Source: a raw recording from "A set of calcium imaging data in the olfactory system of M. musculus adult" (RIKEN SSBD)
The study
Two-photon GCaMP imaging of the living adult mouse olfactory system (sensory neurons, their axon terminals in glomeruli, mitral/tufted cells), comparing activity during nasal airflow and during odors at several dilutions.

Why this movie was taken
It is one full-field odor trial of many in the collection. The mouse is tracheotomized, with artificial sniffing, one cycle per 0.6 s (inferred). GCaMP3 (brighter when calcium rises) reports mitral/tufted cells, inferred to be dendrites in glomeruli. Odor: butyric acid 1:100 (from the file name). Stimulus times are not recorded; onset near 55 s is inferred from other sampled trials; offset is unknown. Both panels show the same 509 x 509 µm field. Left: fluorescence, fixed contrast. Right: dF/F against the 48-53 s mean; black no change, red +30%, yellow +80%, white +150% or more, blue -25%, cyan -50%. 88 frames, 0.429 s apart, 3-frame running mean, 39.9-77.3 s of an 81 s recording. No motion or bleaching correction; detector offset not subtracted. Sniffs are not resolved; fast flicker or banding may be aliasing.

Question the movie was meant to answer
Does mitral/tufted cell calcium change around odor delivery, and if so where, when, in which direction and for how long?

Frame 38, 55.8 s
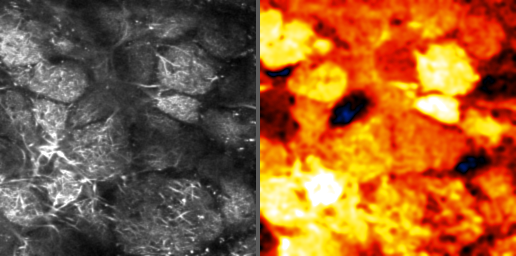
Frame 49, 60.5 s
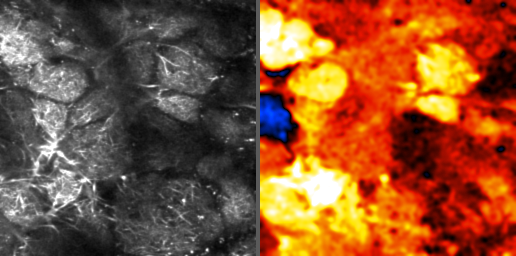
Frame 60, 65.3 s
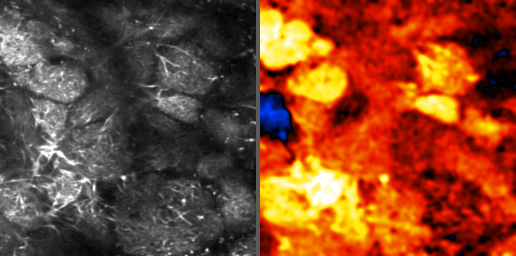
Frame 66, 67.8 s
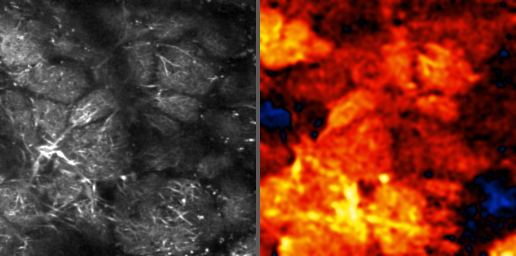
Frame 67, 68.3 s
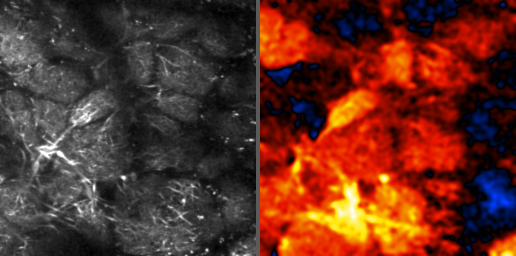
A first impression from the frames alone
A glomerulus excited at both odor edges but almost silent at full odor. Seen: these tufts rise to almost +50% at 55.8 s, fall to near reference by 57.5-58.0 s and climb slowly to about +23%. They dip again at 67.4 s, then reach about +55% by 69.6 s, above the onset peak. Delayed lateral inhibition could explain this. Inference: a high-affinity receptor is another option. Its sensory neurons would fire while butyric acid is rising or washing out, but enter depolarization block at full strength. Depolarization block at strong stimulation is known in sensory neurons; nothing here shows it directly. This would link the onset transient, the mid-odor silence and the offset burst through concentration alone.

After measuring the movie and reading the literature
Smell unit fires at odor start and end
In 3 of 3 trials of strong butyric acid in one mouse brain field, one patch of smell-relay dendrites lit up for about a second as the odor arrived, stayed dim while the odor was on, and lit up again as its neighbours faded; why it does so was not tested.

The cause of this response cannot be decided here: weak odor, sensory-terminal and odor-concentration measurements are all missing. What is seen is sound. A glomerulus collects input from one receptor type and passes it to mitral and tufted cells. In 3 of 3 trials of one field at one nominal dose, one glomerular territory lights up at odor onset, drops, and lights up again at offset. In movie 8 it peaks at +51% (55.8 s), falls to +12.5% (+4% in its left half), climbs to +26%, dips to +15.5% at 67.4 s and rebounds to +53% at 69.6 s. Trial traces correlate at 0.78-0.91.

The bursts are not made by processing. Drift is at most 0.2 pixel, both bursts survive subtraction of the neighbouring dark gap in all trials, and a 1.3 s running mean cannot create a burst 12 s later. Two details of the first reading are narrowed. The rebound clearly exceeds the onset peak in only 1 of 3 trials. The middle is low rather than silent, and falls below baseline in only 2 of 3 trials, after subtraction.

The suggested mechanism, a sensitive receptor silenced by depolarizing block at full odor, has close precedent. PMC11633753 reports the same three-part response for the most sensitive glomerulus under strong odor and traces it to sensory neurons. In agreement, this territory responds earlier than 97, 108 and 101 of 119 same-row blocks, and its rebound trails the fall of fast neighbours by 1.0-1.4 s. I give block about 45%.

Several measurements go against it. Concentration alone does not predict the mid-odor climb or the dip before rebound. Of 12 regions, 3 others, all excited during the odor, dip and rebound at offset too in every trial, although only this territory then rises above its pre-offset level. In PMC11633753 the glomerulus lagged at strong odor; here it is early. The largest field response came with the largest onset burst. Early response does not predict cut-off elsewhere in the field once this territory is removed.

Inhibition released at offset (about 30%) fits the timing equally well and is the account PMC11908152 gives for weak high-dose output, while PMC8059884 argues that suppression mostly follows reduced input. A shared offset event may drive much of the second burst (about 20%).

The source paper was not found. What remains new is one more example, with butyric acid, of a published kind of response; interest is modest.

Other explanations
1. Delayed inhibition within the bulb, released at offset: about 30%. FOR: the drop begins while the field is near its maximum and the rebound follows the neighbours' fall; PMC11908152 explains reduced high-dose output of sensitive glomeruli by inhibition. AGAINST: PMC8059884 reports little evidence for lateral or feedforward suppression of mitral/tufted cells beyond reduced glutamate drive; does not predict the dip before rebound. Test needed: terminals of the same glomerulus; not available.
2. A shared offset event (airflow, valve, residual odor) as main cause of the second burst: about 20%. FOR: 4 of 12 regions dip and rebound together in 3 of 3 trials. AGAINST: other regions, including upper-right, big left and the dark gap, do not; only this territory among the four rises above its pre-offset level; it does not explain the mid-odor drop.
3. Mixed structures, stray light, motion or scaling: about 5%. FOR: halves differ mid-odor; residual signal depends on neuropil weight. AGAINST: drift <=0.2 px, sharp outline, bursts survive subtraction, 3 of 3 trials.

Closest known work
PMC11633753 (opened, passages read): nearest. Same: two-photon GCaMP of mouse mitral/tufted glomeruli; under strong odor the most sensitive glomerulus gives a brief onset response, falls to or below baseline and rebounds after a delay; attributed to depolarizing block using terminal imaging, antagonists and a model (ethyl tiglate; similar block-like dynamics for hexyl acetate). Differs: here butyric acid, GCaMP3, tracheotomy and artificial sniffing, one dose, no terminals, early rather than lagging onset, slow mid-odor climb, dip before rebound. Left as new: only another odor/glomerulus example and the shared offset dip.
PMC11908152 (opened, passages read). Same: sensitive mitral/tufted glomeruli lose response at high dose. Differs: explained by inhibition, described as not rapid adaptation; no rebound passage found.
PMC8059884 (opened, passages read). Same: transient and biphasic responses, suppression matched by glutamate input. Differs: no offset rebound in passages read.
PMC6175855 and PMC8474650 (opened): no matching result found by keyword.
PMC3578271 (abstract only): onset and offset coding in juxtaglomerular cells, a different cell class.

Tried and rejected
Motion, repeated frames, saturation: rejected as cause. Neuropil as source of either burst: rejected; as source of the residual mid-odor signal: not excluded. 'Early responders are the ones cut off' as a general rule: Spearman -0.65, -0.54, -0.48 over blocks, but -0.41, -0.14, -0.02 without this territory, so not general. 'Rebound exceeds onset' as reliable: 1 of 3 clearly. 'Earliest glomerulus': not held, 11 to 22 of 119 same-row blocks match or exceed it. Below-baseline suppression: 2 of 3 trials, only after subtraction. Dose dependence: one nominal dose, not testable.

